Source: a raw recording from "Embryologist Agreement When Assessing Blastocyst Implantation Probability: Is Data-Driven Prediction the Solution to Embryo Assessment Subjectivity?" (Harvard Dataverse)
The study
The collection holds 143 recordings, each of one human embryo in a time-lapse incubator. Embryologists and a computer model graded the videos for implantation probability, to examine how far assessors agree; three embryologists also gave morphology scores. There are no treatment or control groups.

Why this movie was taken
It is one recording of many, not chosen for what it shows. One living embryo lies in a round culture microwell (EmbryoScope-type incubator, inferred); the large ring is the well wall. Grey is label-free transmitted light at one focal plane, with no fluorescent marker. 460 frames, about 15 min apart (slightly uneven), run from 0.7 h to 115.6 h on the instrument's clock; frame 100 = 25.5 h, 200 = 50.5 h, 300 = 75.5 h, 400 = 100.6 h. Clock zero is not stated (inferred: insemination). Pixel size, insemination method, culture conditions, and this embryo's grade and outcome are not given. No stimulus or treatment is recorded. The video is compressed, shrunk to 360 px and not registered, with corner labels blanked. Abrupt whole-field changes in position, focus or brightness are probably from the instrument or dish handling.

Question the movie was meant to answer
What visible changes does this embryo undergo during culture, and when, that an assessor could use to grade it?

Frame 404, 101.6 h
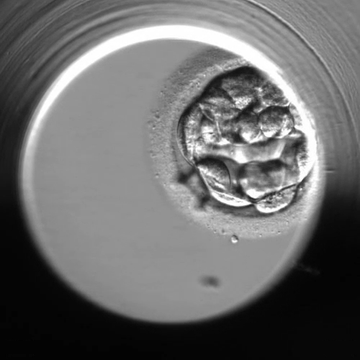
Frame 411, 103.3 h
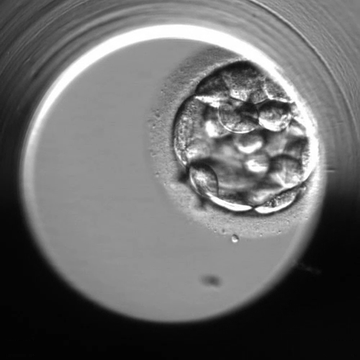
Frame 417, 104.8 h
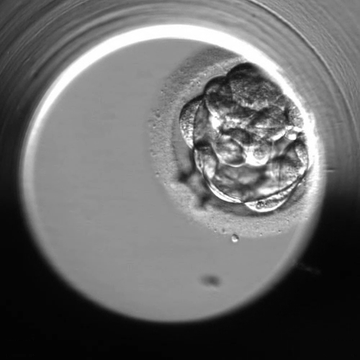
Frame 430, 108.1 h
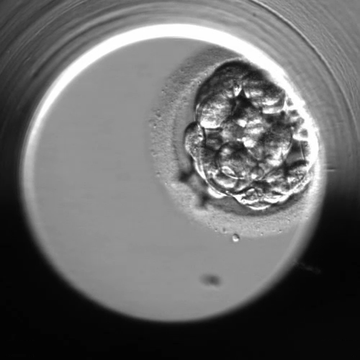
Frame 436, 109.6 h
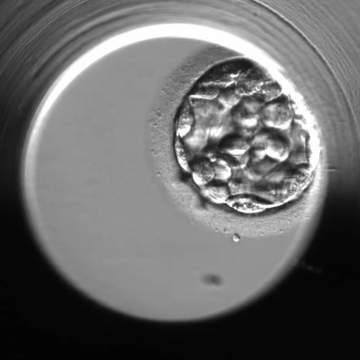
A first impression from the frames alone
Refilling after collapse repeats multi-gap cavitation, and does so faster. Seen: after the collapse, the cavity does not simply reinflate as the former band. At 108.1 to 109.6 h fluid-like clear gaps appear at several places, beside the wall, centrally and under the open-well layer, and the interior clears by about 110.1 h. This resembles the scattered pockets at 96.3 to 99.1 h. The first sequence took about 5 h to a clear band (96.3 to 101.6 h); the second took about 3 h (107.1 to 110.1 h). Inference: collapse may bring inner cells back into adhesion, so pressure must part contacts again, but with pumps and junctions already in place. Overlapping cells above and below focus could mimic separate gaps.

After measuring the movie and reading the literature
Collapsed blastocyst refills through scattered clear gaps
In one human embryo that lost its fluid once, the refill appeared in one focal plane as scattered clear gaps before one open interior was seen, and it was only slightly faster than the first filling when both were measured the same way.

Whether the refill gaps were separate spaces cannot be decided: that needs focal stacks, and this is one plane of one embryo with one full collapse.

The collapse itself is genuine. The well did not move measurably, while the visible outline fell from about 9,550 to 6,000 px2 between 103.3 and 105.1 h. Inner cells swept across the cavity and looked rounded and separate. For about 3 h there was almost no net growth. From 108.1 h clear gaps enlarged beside both walls, above the bottom wall cell and between inner cells, and by 110.1 h the interior was clear. The described scattered refilling is therefore visible.

Two details do not hold as written. The first filling shows a cleft already at 94-95 h. After collapse, narrow clefts are visible by eye in frames 418-426, before the stated start. Against calling these leftover fluid, the texture detector finds no more clear area at that time than in the morula, and less than at 97-100 h.

The speed contrast mostly reflects unequal end points: about 10% of the interior was clear at 101.6 h, but 26% at 110.1 h. With matched thresholds the first clearing took 2.2-2.5 h and the second 1.5-2.0 h; outline expansion took 1.7 versus 1.0 h. The second was faster in every setting, but by two or three frames in one pair of events. From the collapse minimum, recovery took about 5 h.

The proposed cause, re-adhesion followed by pressure parting contacts, is untested. Rounded-looking cells and clefts argue against full re-sealing; the detector result argues the other way. Projection could also produce the pattern, since cells above and below focus can divide one cavity in the image, and the detector splits an apparently open interior into ten patches.

At first cavitation, two of three other embryos show several gaps and one mainly a single gap. None showed a full collapse in the frames sampled, so the refill pattern has no replicate. KNHE_1324 seemed to lose an early pocket at 302-303 and then opened gaps at old and new places, a partial and uncertain parallel.

The nearest human paper I opened reports that most collapsed blastocysts re-expanded within 3 h; mouse work describes multiple pockets coalescing over 2-3 h. What remains is a description of one refill. Searches covered open papers only, and the source paper could not be read. I rate this a case of a known kind, with enlargement of remaining clefts only the leading account.

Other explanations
(1) True re-cavitation: contacts re-adhere and are parted again, giving separate lumens that merge. About 0.25. For: near-zero detected clear area for 3 h, then scattered patches; KNHE_1324 reopened at old and new places. Against: rounded-looking cells and visible clefts; no adhesion or connectivity readout. (2) Optical overlap: one cavity divided only in projection by cells above and below focus. About 0.25. For: the detector splits an apparently open interior into 10 patches. Against: sharp wall-side gaps at 431-433 grow in order, but this does not show separateness. (3) Stage or splice artefact: below 0.02. Speed: more cells, existing pumps and junctions, a different cavity position relative to focus, or an error of two to three frames are all possible.

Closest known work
Nearest opened: PMC11247853 (passages), human: recovery timed from minimum cavity; mean about 1 h; most gradually re-expanded within 3 h. Same event; the passages read do not describe gap pattern or compare with first filling. PMC6912163 (passages), mouse: early fluid makes multiple pockets and microlumina that coalesce over 2-3 h. Same: several gaps to one cavity. Differs: first cavitation, micrometre lumens, fluorescence. PMC8445475 (passages): theory of microlumen coarsening; not refill after collapse. PMC10656516 (abstract only): vesicle physics. PMC6993169 (passages): human collapse and pregnancy; re-expansion needs Na+ transport. PMC6334947 (passages): thawed human blastocysts, expansion rate correlates with trophectoderm cell number. PMC8956752 (passages): re-expansion graded by extent. Left as new: only a description of the gap pattern in one human refill, with a matched timing against first filling.

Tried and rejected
Texture thresholds 2 and 3 hardly fired even on the visible cavity at 103 h, so were discarded; thresholds 5-9 were checked against a morula (median 15.7) and an expanded cavity (6.4). Gap counting was rejected because an apparently single cavity gives as many patches. Texture-mask area in other embryos failed for expanded blastocysts, so a dip in it is not read as a collapse and a brief collapse between sampled frames is not excluded. Splice or stage jump tested and rejected.

